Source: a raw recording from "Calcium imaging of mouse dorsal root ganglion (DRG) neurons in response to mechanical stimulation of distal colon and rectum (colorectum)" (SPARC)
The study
The authors remove the colorectum, spinal nerves and attached DRGs, keep them alive in warm Krebs solution, stimulate the colorectum mechanically and then chemically, and map which DRG neurons respond.

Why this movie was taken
It is one of many recordings made to characterise colorectal sensory neurons across ganglia. This is the T13 ganglion of a 23-week male, zymosan group. VGLUT2 sensory neurons express GCaMP6f (brighter when calcium rises); widefield. The file name suggests graded colorectal distension (15 to 60 mmHg), but this is not certain; onset times are not recorded. Only a small share of a ganglion's neurons serve the colon. Top: fluorescence as deposited, reduced in size. Bottom: the same field, aligned, showing each spot's rise over its baseline relative to its surroundings (black none, white 4%), lightly smoothed; it hides field-wide changes, and movement, focus shifts or debris can also light it up. Rings or crescents there when tissue shifts are probably dust. 175 frames, about 35 s (estimated from this mouse's other recordings), one kept in 12, so brief events can be missed. Scale unknown.

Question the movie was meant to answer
Do any neurons in this ganglion change their calcium signal during the stimulus, and if so where and when?

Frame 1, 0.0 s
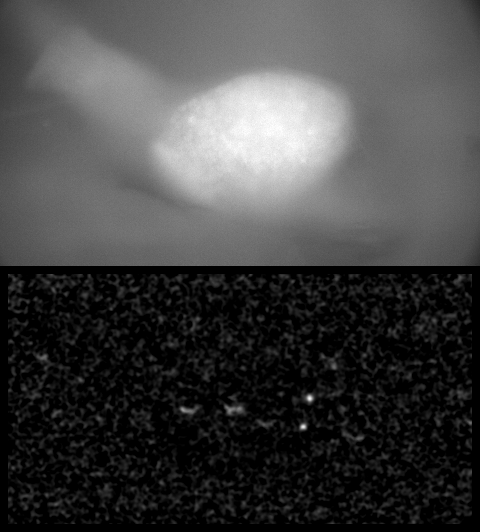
The T13 ganglion holds the cell bodies of sensory neurons, packed into a swelling on a spinal nerve or root, whose paler trunk leaves at one end. Each neuron has a single axon that splits, one branch running to the periphery and the other to the spinal cord. Some thoracolumbar neurons reach the colorectum through splanchnic nerves. When the gut wall stretches, mechanically gated channels in their endings depolarise the membrane, and spikes travel toward the ganglion. Spikes that invade the cell body open voltage-gated calcium channels, and GCaMP6f brightens, then fades over a second or so as calcium is cleared. Distension, if that is the stimulus here, would test which cells carry this signal; zymosan, which inflames the colon and sensitises its afferents in other work, might enlarge the response.

Most of the ganglion appears to be at rest: its glow is mainly resting GCaMP6f, with single somata only faintly resolved. Two compact, soma-like spots close together, away from the nerve trunk, already stand above their baseline, so two neurons are probably active. One frame cannot say whether they fire spontaneously, respond to a stimulus already begun, or merely reflect a focus difference. The crescents elsewhere are more likely dust shifted against the tissue than neurons.

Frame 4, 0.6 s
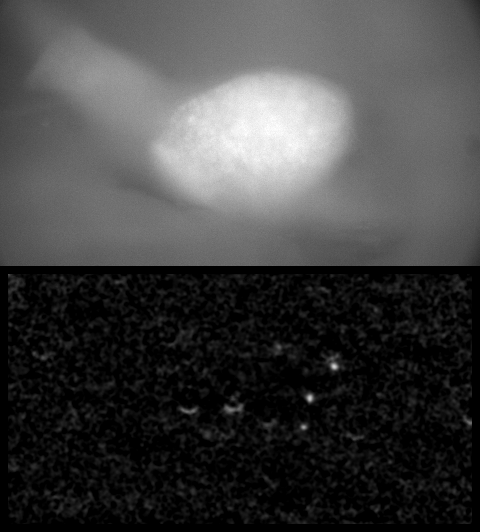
A third neuron probably joins the two active ones, while one of those begins to recover. The new soma-like spot, near the ganglion's edge at the end away from the nerve trunk, was barely above baseline at first. It climbs over about 0.4 s and then levels off, as somatic calcium would if a short burst of spikes opened voltage-gated channels faster than pumps could clear the ion. Its lower neighbour fades over the same interval, consistent with firing that has stopped or slowed so that clearance wins. The middle cell stays high, so it is probably still spiking.

Three time courses at once argue against a uniform shift in focus or position, which strengthens the earlier reading of neuronal activity. The newest spot is less certain: it has a ragged halo, and the ganglion's somata look slightly softer. Nothing yet ties these cells to the colorectum, and most of the ganglion remains quiet.

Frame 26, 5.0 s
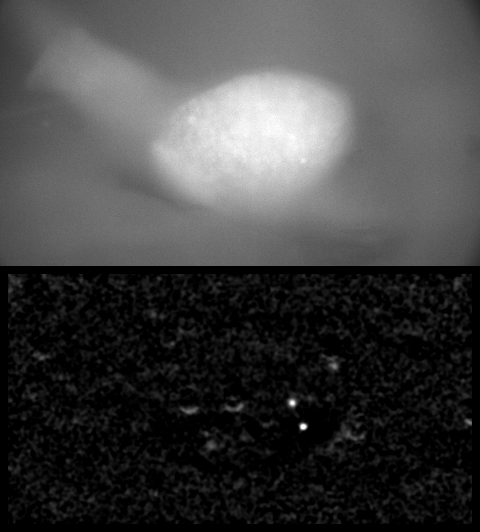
A fourth neuron switches on and the lower one fires again, while the middle cell recovers and the edge cell appears to fire in weakening bursts. The new soma, just to the nerve-trunk side of the middle cell, goes from background to bright between 2.0 and 2.8 s and then holds at nearly 5% above baseline in the raw fluorescence. The lower cell makes a small rise to about 1.5 s, sinks until 3.4 s, then climbs from 3.6 s to above 7% by 4.6 s. Abrupt rises in single somata fit bursts of spikes admitting calcium, and the sustained plateaus suggest continued firing or slow clearance.

The middle cell fades over about 4 s, so its earlier brightness may have been slow clearance rather than the continued spiking I inferred. The edge cell peaks near 1.2 s, sags, and rises again at about 2.6 and 4.6 s while its dust halo stays steady. Such separate rebounds support a real neuron beside a piece of dust. Nearer the nerve trunk, a weak compact spot swells from about 3.4 s to 4.8 s and begins to fade, probably a faint or slightly out-of-focus neuron.

Staggered onsets could mean different distension thresholds or ongoing spontaneous firing. The lower cell's repeat burst shows that it can reactivate, but without stimulus timing it does not identify a colonic afferent.

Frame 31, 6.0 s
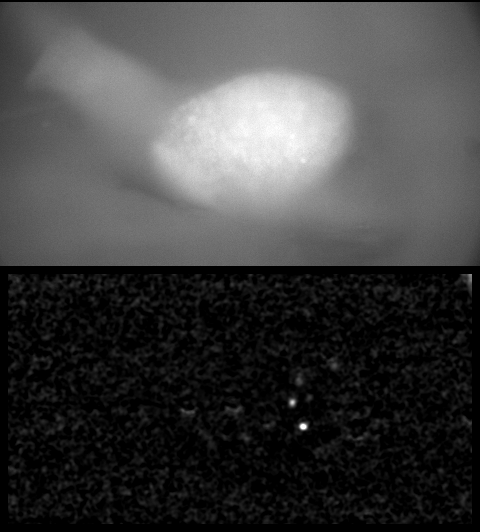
The two brightest neurons part ways: the lower one holds its calcium high while the fourth begins to recover. The lower soma stays at about 7 to 8% above baseline in the raw fluorescence, with no downward trend more than 1.5 s after it reached its peak. That probably means spikes are still admitting calcium, because clearance alone would have produced a decline by now. The fourth soma dims gradually, mostly after 5.4 s, as expected if its firing has slowed or stopped and clearance now outpaces entry.

A faint patch just beyond the fourth cell, away from the lower one, emerges slowly from about 5.2 s. It could be a weakly active or deeper, out-of-focus neuron, but its blurred, elongated form and the slight tissue drift make this uncertain. The edge cell wanes to a small remnant. The dust crescents weaken as the tissue shifts, so movement may add to its last change, but its core stays compact. The weak spot nearer the nerve trunk also fades. No wider recruitment appears.

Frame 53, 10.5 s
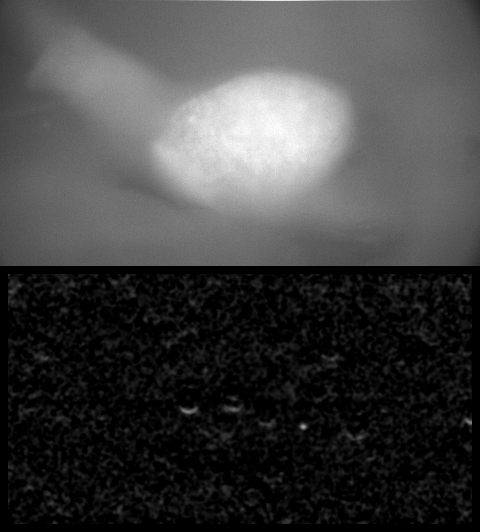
The ganglion is returning toward rest as both brightest neurons recover, the lower one much later than the fourth. The fourth soma falls until about 6.4 s, brightens again slightly to 6.8 to 7.0 s, then decays to near background by about 9.5 s. The small rebound suggests a few more spikes before pumps and exchangers clear the remaining calcium. The lower soma stays near 7 to 8% above baseline until about 7.6 s, dips, partly recovers by 8.6 s, and falls from about 9.0 s to roughly half its plateau by 10.5 s. A flat, rippling plateau of about 5 s from its rise favours continued or repeated spiking, as a slowly adapting afferent could produce, over one large load being slowly cleared. Its decline begins before the dust crescents sharpen near the end, so movement is not the main cause.

The patch beyond the fourth cell holds as a weak spot to about 7 s, then spreads into a diffuse haze and fades. A faint, deeper cell or scattered light from tissue movement would both fit. The edge cell reaches background by about 9 s, and the weak spot nearer the nerve trunk briefly returns around 9.9 s. No strong new soma is recruited, and the stimulus timing remains unknown.

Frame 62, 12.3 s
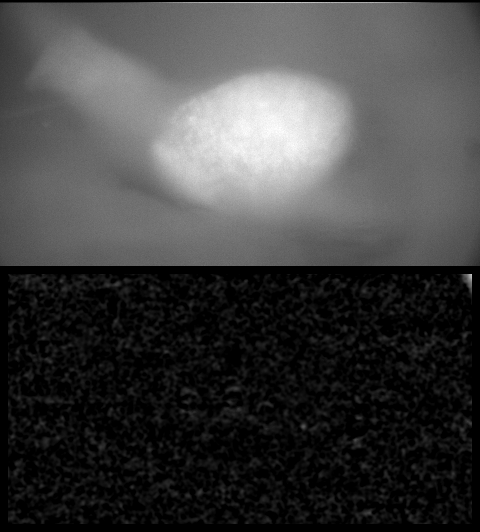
The lower neuron finishes most of its recovery, and the ganglion is close to rest. Its soma dims gradually from 10.5 s and is barely above the background flicker by 12.3 s. With no new upstroke on the way, its spiking has probably stopped or become too sparse to offset clearance by pumps, exchangers and mitochondria.

The dust crescents nearly vanish by 12.3 s as the tissue moves again, yet the soma does not brighten. This makes it less likely that the earlier tissue shift caused its decline, although slightly softer somata leave room for a small focus effect in the last step.

A faint diffuse patch between this cell and the ganglion's upper edge flickers around 10.9 to 11.3 s, too weak and blurred to call a neuron. No other soma is recruited. This lull could mean that a stimulus ended, that the afferents adapted, or that spontaneous firing paused.

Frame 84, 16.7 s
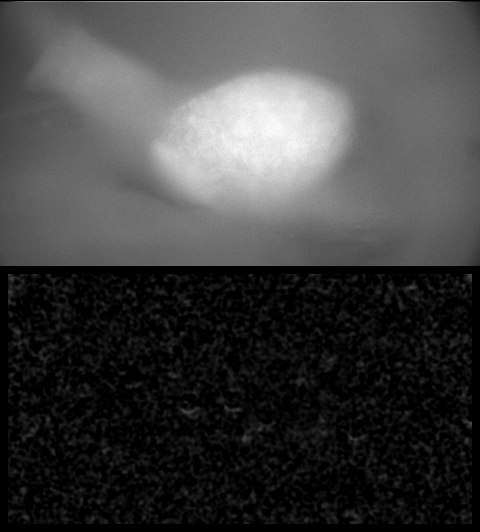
The ganglion stays quiet for these 4.4 s: none of the earlier bright somata rises again and no new neuron is clearly recruited. The lower neuron loses the last of its visible signal over about the first second and stays at background, so its calcium has been cleared and any firing is too sparse to rebuild it. A sizeable somatic transient, fading over about a second, should have been caught at this sampling, although single spikes or a weak response in a deep cell could escape.

The dust crescents return by 13.1 s, persist to 15.9 s, then flip orientation at 16.7 s as the tissue moves, yet no soma lights up strongly with them. Movement of this kind therefore does not reproduce the earlier bright spots, which supports their reading as calcium signals.

At the site of the faint patch seen beyond the fourth cell at 5 to 7 s, a weak signal of about 0.7% reappears from about 14.9 s and persists. Its return to the same place hints at a weakly active or deep neuron, though it is near the flicker. A fainter haze in the lower part of the ganglion at 15.9 to 16.7 s overlaps the shift and is more likely movement or focus.

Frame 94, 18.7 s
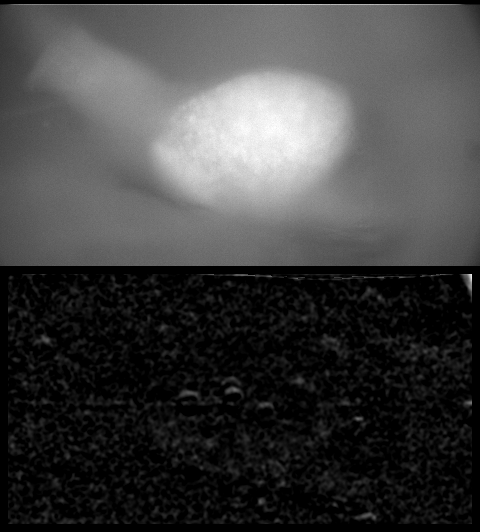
The earlier bright neurons stay at rest, and no soma gives a clear calcium response, even though the tissue moves more. The lower neuron has now shown no new upstroke for over 5 s after its recovery, so any firing is probably too sparse to build up calcium faster than it is cleared.

The haze noted at 16.7 s strengthens into a broad band across the lower ganglion from 17.1 to 17.7 s. It then fades by 18.3 s along with the dust crescents and faintly returns when they flip at 18.7 s. Because it follows the movement and resolves no somata, tissue shift or focus is likelier than many deep neurons firing together.

The weak spot beyond the fourth cell's resting place strengthens to about 1% by 18.5 s and holds its place through the shift. It has now lit up twice at one site, so it could be a neuron admitting a little calcium, but it stays small and partly follows a time of movement. The weak site nearer the nerve trunk also rises slightly from about 17.5 s. The movement might come from the preparation being tugged, though nothing here ties it to distension.

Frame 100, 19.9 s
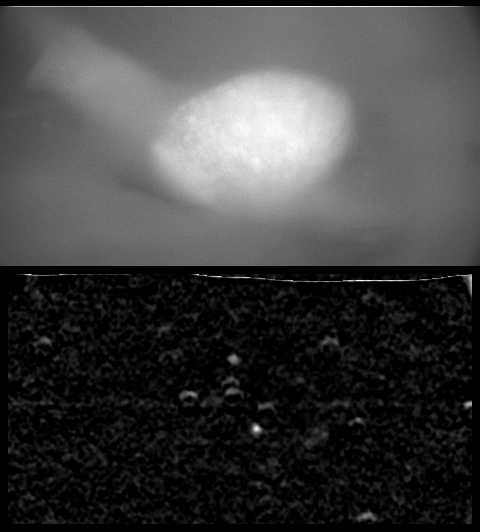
Two neurons switch on almost together, ending about 7 s without a strong response. Both somata emerge at about 19.1 to 19.3 s. The one nearer the ganglion's upper edge rises quickly to 19.7 s and then more slowly, while the one in the central lower part keeps climbing to 19.9 s, when it also stands out in the raw fluorescence. The slowing fits a brief burst whose calcium entry soon balances clearance. The longer climb suggests continuing spikes, each adding calcium before the last load is removed. The dust crescents change little during these rises, so movement is a poor explanation. Neither soma lies at the site of any earlier bright neuron, so these are different cells.

The weak spot that strengthened at 18.3 to 18.5 s fades a little instead of growing, so it remains at most a weak response. The lower haze also subsides, leaving a diffuse patch. Near-simultaneous onset could reflect a shared stimulus, perhaps a distension step, but coincident spontaneous firing remains possible.

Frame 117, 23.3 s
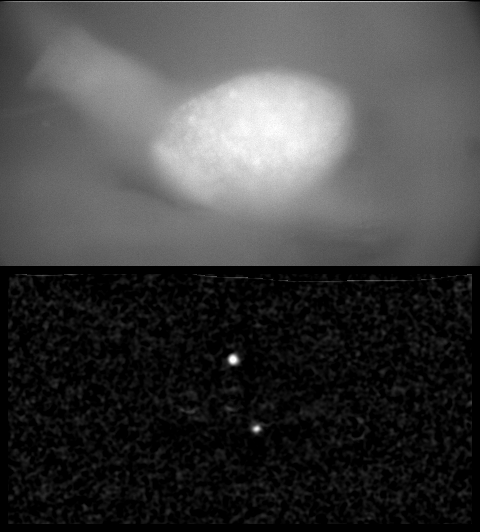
The two neurons follow separate courses: the upper one dips and fires again more strongly, while the lower one holds its calcium high and then begins to recover. The upper soma fades slightly by 21.1 s, climbs from 21.5 s, and reaches about 5.6% above baseline by 23.3 s, when it also stands out in the raw fluorescence. That fits a first short burst partly cleared by pumps and exchangers, then a second, probably denser run of spikes that adds calcium on top of the remainder.

The lower soma brightens to about 6% by 20.5 s and goes on rising slowly to about 7% at 22.0 s, so entry keeps slightly ahead of clearance, as sustained firing would allow. It then declines from about 22.3 s. This begins while the dust crescents are still strong, before they almost vanish at 23.3 s, and the upper soma stays bright throughout, so movement is not the main cause.

A shared stimulus could still drive both cells, with different adaptation or thresholds, as could independent spontaneous firing. No third soma convincingly joins them.

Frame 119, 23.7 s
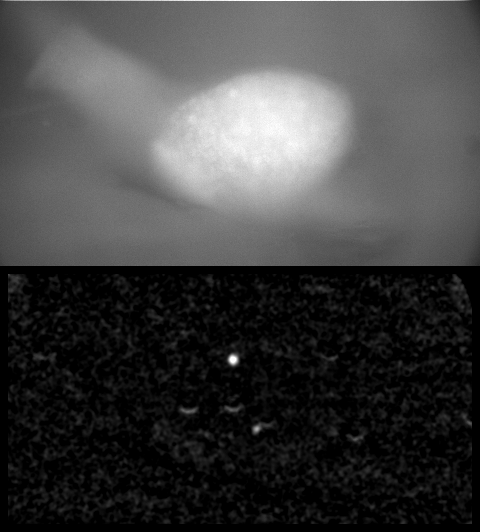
The lower neuron keeps recovering while the upper one holds its calcium high. The lower soma dims step by step over these 0.4 s and is now well below its neighbour, a pace that fits GCaMP6f reporting clearance by pumps and exchangers after firing has slowed or stopped. The dust crescents reappear, yet the soma goes on fading rather than rebounding, which supports calcium recovery over a movement effect. The thin streak now beside it is probably another piece of dust, not a process or a second cell.

The upper soma stays compact, bright and fixed in place through the same movement. Its raw fluorescence is flat at nearly 6% above baseline, so its spikes are probably still replacing the calcium that is cleared, although so short an interval could miss a slow decline. A faint haze in the lower ganglion returns with the shift, as it did around 17 s, and resolves no new neuron.

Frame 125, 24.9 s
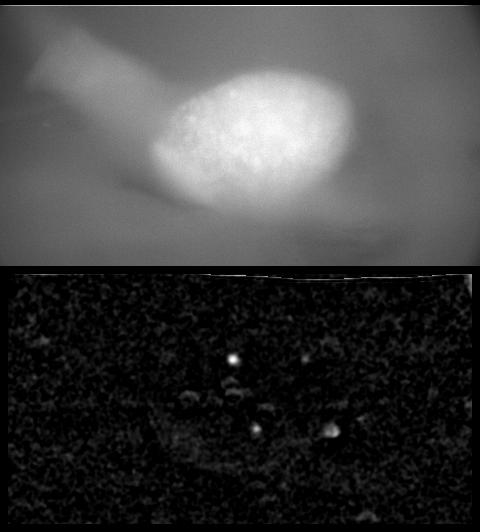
A third neuron joins the two already active, and a fourth, weaker one rises with it. The third soma, near the ganglion's lower edge on the side away from the nerve trunk, brightens gradually from about 23.7 s, most clearly between 24.3 and 24.9 s. A climb of about a second suggests repeated spikes, each admitting calcium before the last load is cleared. Much of the rise precedes the tissue shift that flips the dust crescents at 24.9 s, so movement is a poor sole explanation. Its broad, uneven outline could mean a large soma, two adjoining cells or one slightly out of focus.

A weaker compact spot level with the upper neuron grows steadily from about 24.1 s to well above the flicker and survives the shift. It is probably a fourth neuron: a soma at this same site is also active in a mucosal-shear recording of this ganglion. The upper neuron stays high but sags slightly, while the lower one stops fading and rises a little around 24.7 s, so brief firing may have added calcium. Staggered recruitment would fit a growing distension with different thresholds, but spontaneous firing remains possible.

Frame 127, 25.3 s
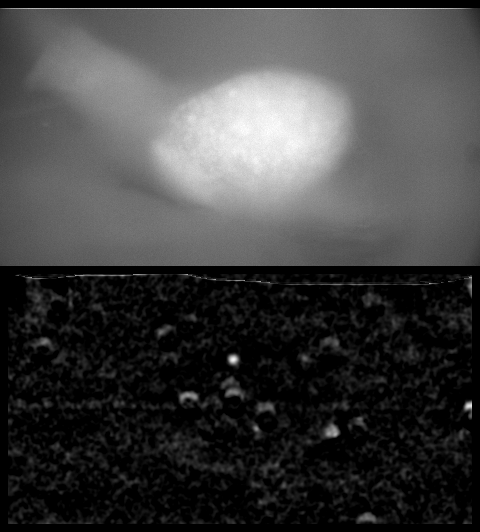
The third neuron is finishing its climb over these 0.4 s while the others level off or lose calcium, and no further cell joins them. The upper soma stays compact and nearly 5% above baseline, so continuing spikes are probably still replacing most of the calcium that its pumps remove. The third neuron, near the ganglion's lower edge, still gains slightly, as expected when entry is coming into balance with clearance.

The lower neuron dims to a small remnant, which would fit sparse firing giving way to clearance. However, the tissue is shifting, the dust crescents sharpen, and the dark side of one lies right beside this soma, so part of the loss may be shadow rather than calcium recovery.

The fourth cell, level with the upper neuron, keeps most of its weak signal through this movement, with only a slight sag. That supports a small calcium response that has reached its peak rather than a flicker.

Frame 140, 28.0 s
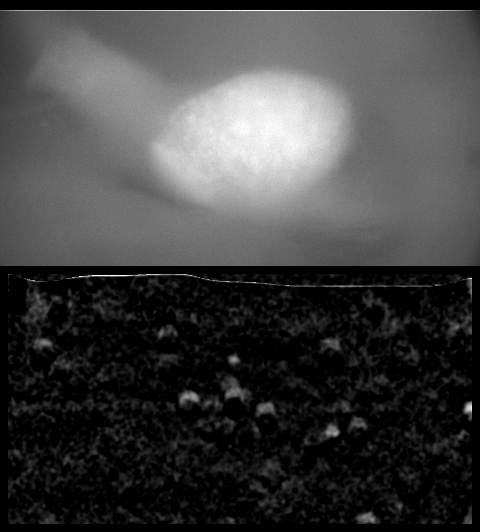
The ganglion moves back toward rest as the upper, lower and weak fourth neurons lose calcium, while the third keeps most of its signal. The upper soma sags only gently until about 26.5 s, then dims to about 3% above baseline by 28.0 s and is no longer distinct in the raw fluorescence. A long, slowly falling plateau followed by a faster drop suggests that spikes kept replacing calcium, at a gradually lower rate, until firing slowed or stopped.

The lower neuron's remnant shrinks to about 1% by 26.5 s, and the fourth cell's weak signal subsides over about a second. The third, near the lower edge, reaches its peak of about 3% near 26.1 s and declines only slightly by 28.0 s, perhaps from sparse firing or slow clearance. The neighbouring crescents hold nearly steady, so a tissue shift poorly explains these losses, though slightly softer somata allow a small focus effect.

No new soma is clearly recruited. Staggered recovery could reflect different adaptation to a shared stimulus or independent spontaneous bursts ending.

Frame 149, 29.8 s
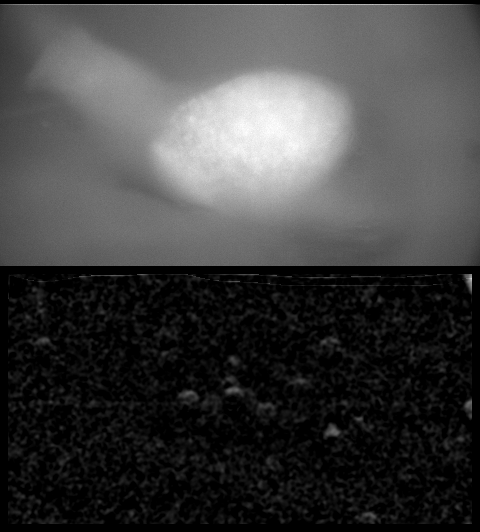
The ganglion settles further toward rest, as the upper neuron nearly finishes clearing its calcium and no other soma shows a strong response. The upper soma goes on dimming throughout and is only faintly above background by 29.4 s, before any large tissue shift. That smooth decline fits pumps and exchangers removing calcium after spiking has stopped or become sparse.

The third neuron, near the ganglion's lower edge, fades a little but keeps a compact signal. When the tissue moves at 29.8 s, the dust crescents weaken sharply, yet this spot remains among the brightest in the ganglion. Residual calcium or sparse firing is therefore likelier than dust.

A faint patch between these two cells builds from about 28.0 s to about 1% by 28.6 s and survives the shift. It lies exactly where weak spots appeared at about 6 s and again at 15 to 20 s, so a weakly active or deep neuron is more plausible than a passing flicker, though the signal is small. Whether a stimulus has ended remains unknown.

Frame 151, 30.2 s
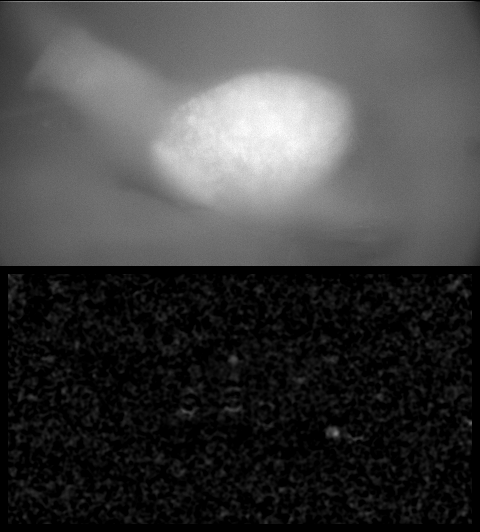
The ganglion stays close to rest: two somata keep a small calcium remnant and no neuron newly fires. The third neuron, near the lower edge, remains compact and the brightest soma while the tissue moves enough to flip the dust crescents. This supports residual calcium or sparse firing over a movement effect. The slight sharpening of its spot coincides with the shift and brings no gain in signal, so it does not show a new burst.

A weaker spot near the upper edge, the upper neuron, also holds through the movement, so its clearance appears slow and not quite finished.

The faint patch between these cells is only slightly weaker at 30.2 s than at 30.0 s and keeps its place as the crescents flip. A weak response in a faint or deep cell, now past its peak, fits better than a movement effect.

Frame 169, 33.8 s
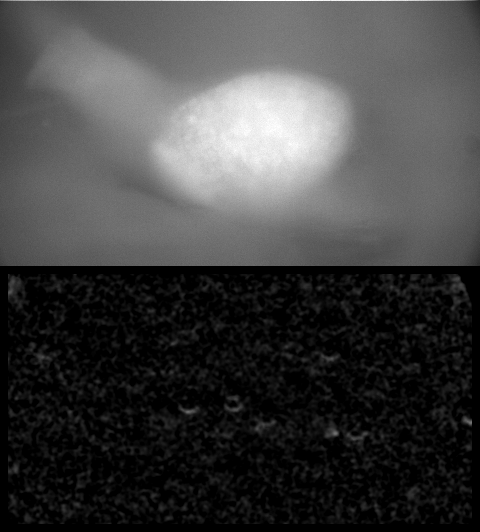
The ganglion ends this stretch almost at rest: the upper neuron finishes its recovery, while the third, near the lower edge, keeps a small signal. The upper soma's remnant weakens after 31.0 s and is lost in the flicker by about 31.8 s, so its calcium is probably back near resting level about 5 s after its plateau ended. The weak patch between the two cells fades away by about 32 s, well after the tissue has settled, as a small calcium load being cleared would.

The third soma dips near 31.0 s and then holds at about 1% without a sustained rise or fall, looking slightly fuller at 32.6 to 33.2 s, changes too small to call new bursts. Some 9 s after it switched on, slow clearance alone is harder to invoke, so sparse spikes may be offsetting it. It lies at the ganglion's rim beside a dust crescent, but the same crescents curved the same way in the first 11 s without any signal here, so dust alone is unlikely. A small focus offset could still contribute.

A faint elongated patch in the lower centre comes and goes like a dust crescent, giving no convincing sign of renewed firing. With no new recruitment and unknown stimulus timing, this quiet could follow a stimulus or simply separate spontaneous bursts.

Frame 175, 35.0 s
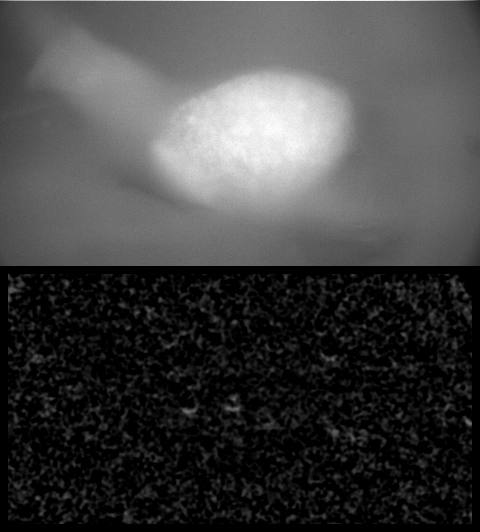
The ganglion ends the recording close to rest, with no neuron newly firing. The third neuron, near the lower edge, keeps its small signal of about 1% to the end, wavering in outline but neither climbing nor clearly falling, which still fits sparse spikes offsetting clearance or a small focus offset at the rim. It looks less distinct at 35.0 s because flicker rises across the whole field in that one frame, not because its calcium falls. The lower-centre patch spreads and shrinks without resolving a soma.

Across the movie, then, a handful of neurons raised their calcium, four in an early cluster before about 12 s and two or three from about 19 s, with a few weaker sites, while most stayed quiet. Two clusters could reflect successive stimulus steps, but staggered onsets and unknown timing leave spontaneous firing possible, and no cell can be assigned to the colorectum.

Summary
The T13 ganglion houses sensory neuron cell bodies. Spikes arriving from peripheral endings, or arising in the ganglion, admit calcium into the soma; GCaMP6f brightens until pumps and exchangers clear it. Most neurons stayed quiet.

Four somata at the end away from the nerve trunk were active early. Two neighbours were already bright at 0.0 s; the middle one faded over about 5 s, while the lower one dipped, rose again from 3.6 s, held about 7% above baseline to 7.6 s and neared baseline by 12.3 s. An edge neuron rose over the first second and rebounded twice before fading by about 9 s. The fourth switched on between 2.0 and 2.8 s, rebounded slightly near 7 s and recovered by about 9.5 s.

After about 7 s without a strong response, two different neurons rose at about 19.2 s. The central lower one peaked near 7% at 22 s; the upper dipped, rose to nearly 6% by 23.5 s and faded fastest after 26.5 s. A broader soma near the lower rim, probably a neuron, rose from 23.7 s to about 3% and kept about 1% to the end. Three weaker sites also flared, one of them repeatedly at exactly the same place. The ganglion ended close to rest.

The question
The movie answers this partly. Yes, some neurons changed their calcium: six convincingly, one probably, and up to three weakly. The clearest evidence is 0.0 to 10 s and 19 to 28 s, where compact somata rise and fall on separate schedules in the raw fluorescence, while movement does not reproduce them. The early four lie at the end away from the nerve trunk; the later pair lie near the upper edge and in the central lower part, and the rim cell again at the far end. The movie cannot say whether these changes occurred during, or because of, a stimulus, and no cell can be assigned to the colorectum. Other recordings of this ganglion give a hint: in a second probable distension run at another focal depth, signals at the sites of the lower and fourth neurons also appear within about the first 10 s and then stay silent, and neither site lights up during mucosal shear. That favours a repeatable link to the distension run over purely random firing, but two recordings cannot prove it.

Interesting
First, the early and late bright groups share no cells. Simple graded recruitment predicts that low-threshold neurons fire again at higher pressure; in lumbosacral ganglia low-threshold muscular afferents answered every step from 15 to 60 mmHg (PMC6513768). Splanchnic afferents adapt faster in other work (PMC6288476), so adaptation, independent inputs or spontaneous bursts are all plausible. I am sure of the separation, but not its cause. Synchronised pressure traces, repeated distensions and cutting the splanchnic nerve would test it.

Second, plateaus of about 3 to 5 s outlast a brief transient. The raw fluorescence is not saturated and stays flat, ripples or even climbs during them, so continued or repeated firing is likelier than slow clearance of one load. Their length resembles the 5 s pressure steps of a related preparation (PMC6513768), which is suggestive only. I am fairly confident in sustained firing; full-rate imaging with simultaneous axon recording would decide.

Third, the early active neurons lie near one another. In other work, inflammation or injury enhances gap-junction interactions between sensory neurons through satellite glia (PMC9916822), and colonic inflammation increases coupling among the glia (PMC4602093), so zymosan might promote such clusters. Confidence is low: four cells could cluster by chance, and their onsets were staggered. Untreated ganglia and gap-junction block would test it.

